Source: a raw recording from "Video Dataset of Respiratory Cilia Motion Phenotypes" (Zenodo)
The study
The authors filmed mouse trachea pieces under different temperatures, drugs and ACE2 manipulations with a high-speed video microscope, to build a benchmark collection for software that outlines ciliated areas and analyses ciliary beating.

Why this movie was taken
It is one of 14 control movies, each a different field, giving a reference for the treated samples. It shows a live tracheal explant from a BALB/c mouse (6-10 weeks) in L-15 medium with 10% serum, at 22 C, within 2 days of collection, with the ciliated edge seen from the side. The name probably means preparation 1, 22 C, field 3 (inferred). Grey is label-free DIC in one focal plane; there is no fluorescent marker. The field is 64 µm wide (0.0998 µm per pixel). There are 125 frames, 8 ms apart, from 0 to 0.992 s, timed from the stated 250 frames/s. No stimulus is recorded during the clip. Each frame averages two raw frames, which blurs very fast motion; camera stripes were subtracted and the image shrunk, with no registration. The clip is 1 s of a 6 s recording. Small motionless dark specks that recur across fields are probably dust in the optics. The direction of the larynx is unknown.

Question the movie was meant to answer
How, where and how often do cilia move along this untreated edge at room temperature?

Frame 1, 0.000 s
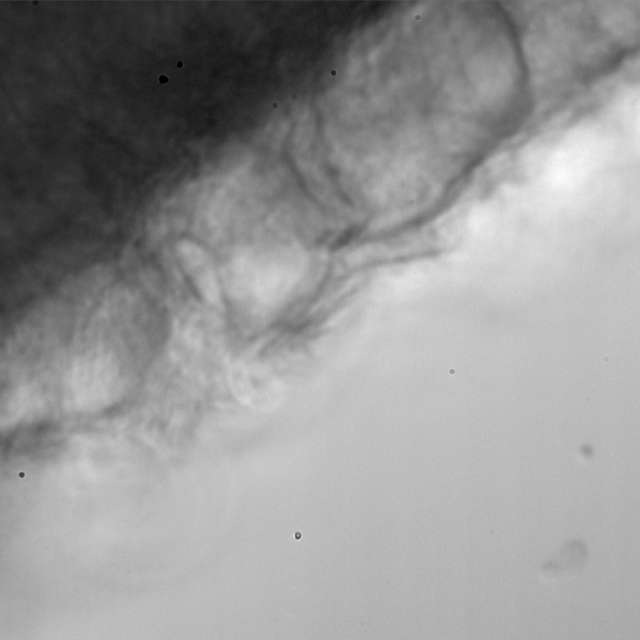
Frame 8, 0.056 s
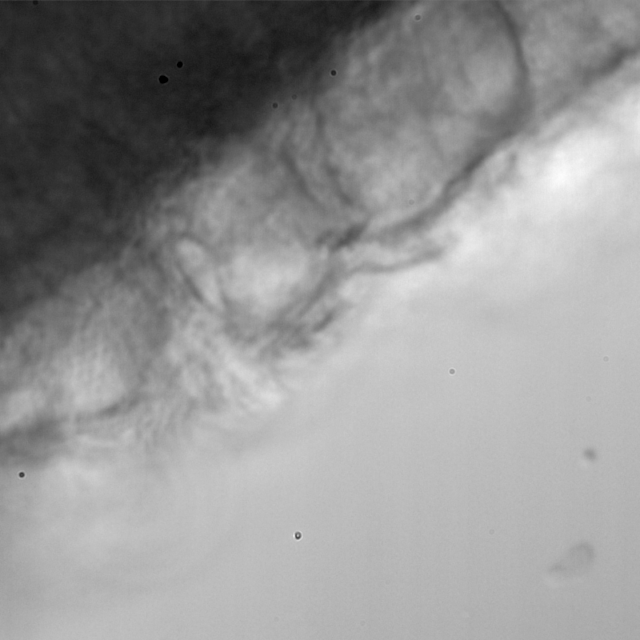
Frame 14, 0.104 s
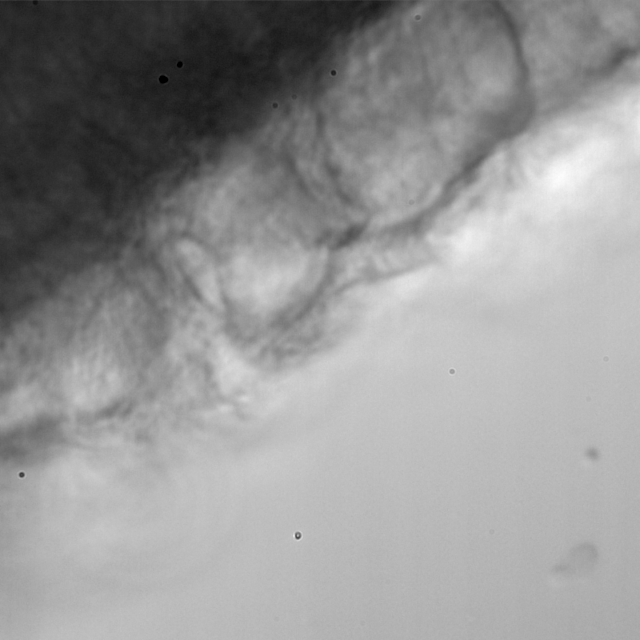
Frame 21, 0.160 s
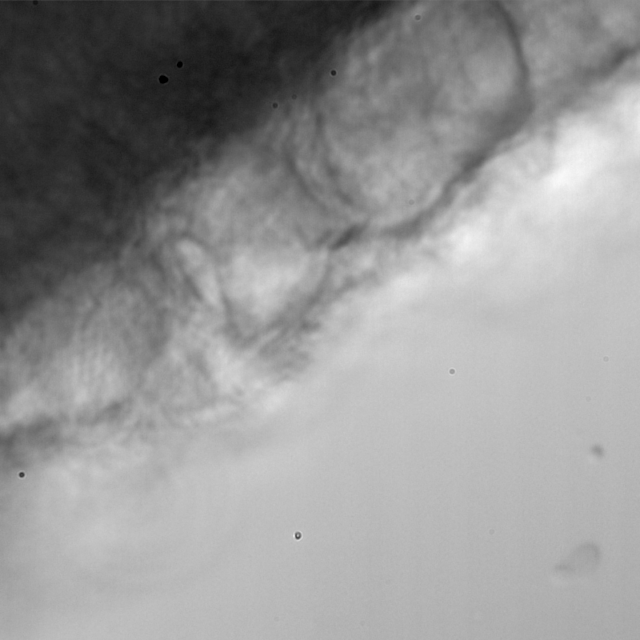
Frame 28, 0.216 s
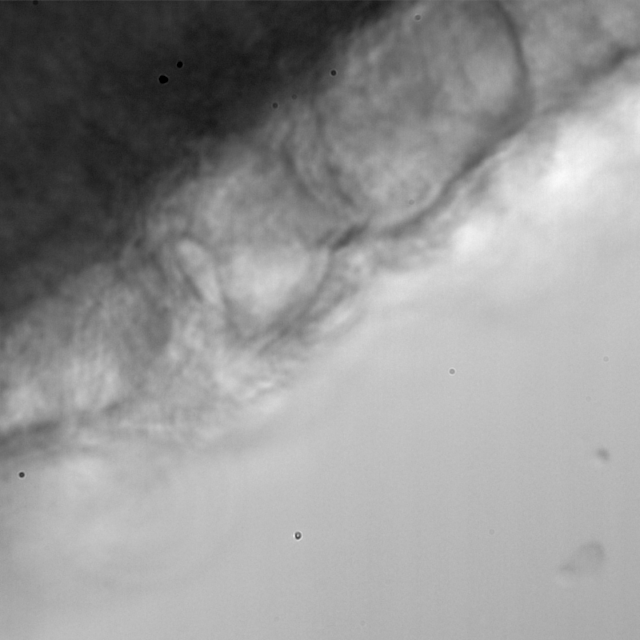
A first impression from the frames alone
A continuous line repeatedly forms about one cilium length off the cell, joined to it by crosswise shafts, as if the tips form a linked roof. Seen: a thin strand runs roughly parallel to the cell surface, a few micrometres off it. It is present at 0-0.11 s and returns at about 0.24-0.32, 0.50-0.58, 0.72-0.83 and 0.94-0.99 s. Crosswise shafts about 4 µm long span the space beneath it in several frames (0.08-0.112, 0.328, 0.56-0.592, 0.848 s), giving a ladder-like form. It spans about 8 µm before joining and about 15 µm with the part along the small cell's flank, too long for one cilium. Inference: the shafts beneath it favour a line of tips over shafts lying flat. The tips could be merely in phase, or held together by mucus or tip-to-tip adhesion. A physical link would change how the group synchronises and loads its beat. The notes raise aligned tips but not a mechanical link.

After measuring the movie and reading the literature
Bent cilia briefly line up; no link shown
On one mouse windpipe cell, a thin line appeared above the surface in all five beats filmed; it looked broken as it came and went, as expected if bent, closely timed but separate cilia overlap in the side view, and nothing in the film shows that they are joined.

First, what could not be tested: nothing in this unlabelled, single-plane clip can show or exclude a bond between cilia, and no cilium was followed from base to tip. The question is whether the line calls for one. It does not.

The line itself is real. At one site it appears in 5 of 5 beats, about four times a second, up to 10-12 um long in four beats and 6-7 um in one. Its dark parts exceed a cell-free null in every beat; the fainter joins between them do not always. The tissue does not drift.

In all four beats followed to the end it rises from about 3 to 4 um from the edge. Its centre moves leftward in 4 of 5 beats and stays put in the third, while free debris drifts right. Movement against transport suggests the recovery stroke, when mouse tracheal cilia are known to carry their tips lower. Bent outer parts of neighbouring cilia would then overlap from the side.

The line also looks composite. Before it is complete, a right or middle part stands alone by eye in 4 of 4 onsets and by automated count in 3 of 4. After it, two or more pieces remain in 4 of 4 endings. In the fourth beat one piece ends as an upright shaft beside a separate fragment. These are breaks in an image: a part leaving focus would look the same, and brief breaks near threshold also occur within the long line.

Simulated unlinked, hooked cilia reach 10 um in 13 of 15 runs with 50 cilia and timing scatter of 2% of a beat, and in 9 of 15 at 5%, but in only 1 of 90 runs with scatter of 10-20%. So no bond is needed, but tight local timing is, and its cause is untested. The posture was hand-chosen, and a row of visible tips was not simulated.

Could the processing have made the line? Averaging 2, 4 or 8 frames shortened the longest run from 12.0 to 11.9, 11.7 and 10.8 um, so temporal averaging does not build it; the unaveraged frames were not available. Side projection and optical blur very probably do join separate shafts. One second gives only five beats.

Other results against my reading: peak times within single beats do not always run right to left, and tangential speeds were inconsistent. A comparable line recurred in 0 of 3 other control movies (long ridges 6-14% of frames, against 48% here), so this is one field's appearance. The record does not mention it. Best reading: ordinary recovery strokes in close time, about 80%; reversible sticking, about 7%.

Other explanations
(a) Row of tips in phase, unlinked: about 10%. For: shafts meet the line (frames 107-109, 76-78), 3-4 um out. Against: smooth dark bars with a tapered right end beyond them (frames 95-97) look like shafts lying lengthwise. Not tested by the simulation: its straight cilia carried no visible tips, so their short lines (maximum 3.6 um) do not count against this rival.
(b) Tips or shafts held by mucus or adhesion: about 7%. For: return in 5 of 5 beats, tight synchrony needed, rarity in other fields. Against: parts appear and disappear separately, the end zones are uncorrelated at zero lag (-0.08 to -0.09), and length changes from about 10 to about 3 um. Parts leaving focus could mimic this, and weak reversible contact is not excluded.
(c) Mucus thread or one long filament: 2%. Against: gone for about 90-140 ms between beats and returning at the same place.
(d) Drift, dust, camera pattern or averaging as the sole cause: 1%. Against: checks. DIC fringes may sharpen or join neighbouring shafts; that is part of the main explanation.

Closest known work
Nearest: PMC6197291 (opened, passages): tips of single mouse tracheal cilia run lower in the slow recovery stroke than in the effective stroke. Same: low recovery path. Differs: isolated, demembranated cilia; no group line. What is left as new is only the picture of several cilia overlapping into a line in one field, which is an appearance, not a mechanism.
PMC11444503 (opened, passages): effective and recovery phase of groups separated by height with optical coherence tomography; metachrony. No ladder.
PMC3555913 (opened, abstract only): quantum dots on mouse cilia tips, asymmetric beat. No line.
PMC11312401 (opened, passages): stroke durations of isolated mouse tracheal cilia; its abstract gives 10 um length, which weakens the argument that the line is too long for one cilium.
PMC12566158 (opened, passages): side-view imaging of mouse trachea; no linked tips in the passages read.
PMC12827581 (opened): no length value retrieved. PMC4518617 (opened): tip tracking in human cilia; no link.
Searches for tip mucins, claws and tip adhesion gave no report of a recurring tip roof in the titles and openings returned.

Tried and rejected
Tangential speed against height as a pivot test: inconsistent, including rightward values; not used. Automated search for two stacked lines at frames 36-47: found one ridge per column, so the second cluster seen by eye above the right end (frames 41-48) is unconfirmed by it. Rung spacing: not claimed, stationary bands. My earlier wording that loose synchrony is enough: withdrawn; scatter of about 5% of a beat or less is needed, and the first run used 5%. Cross-movie detector: can merge neighbouring groups (16.6 um hits at frames 9 and 33) and is noise-prone in the dim movie.

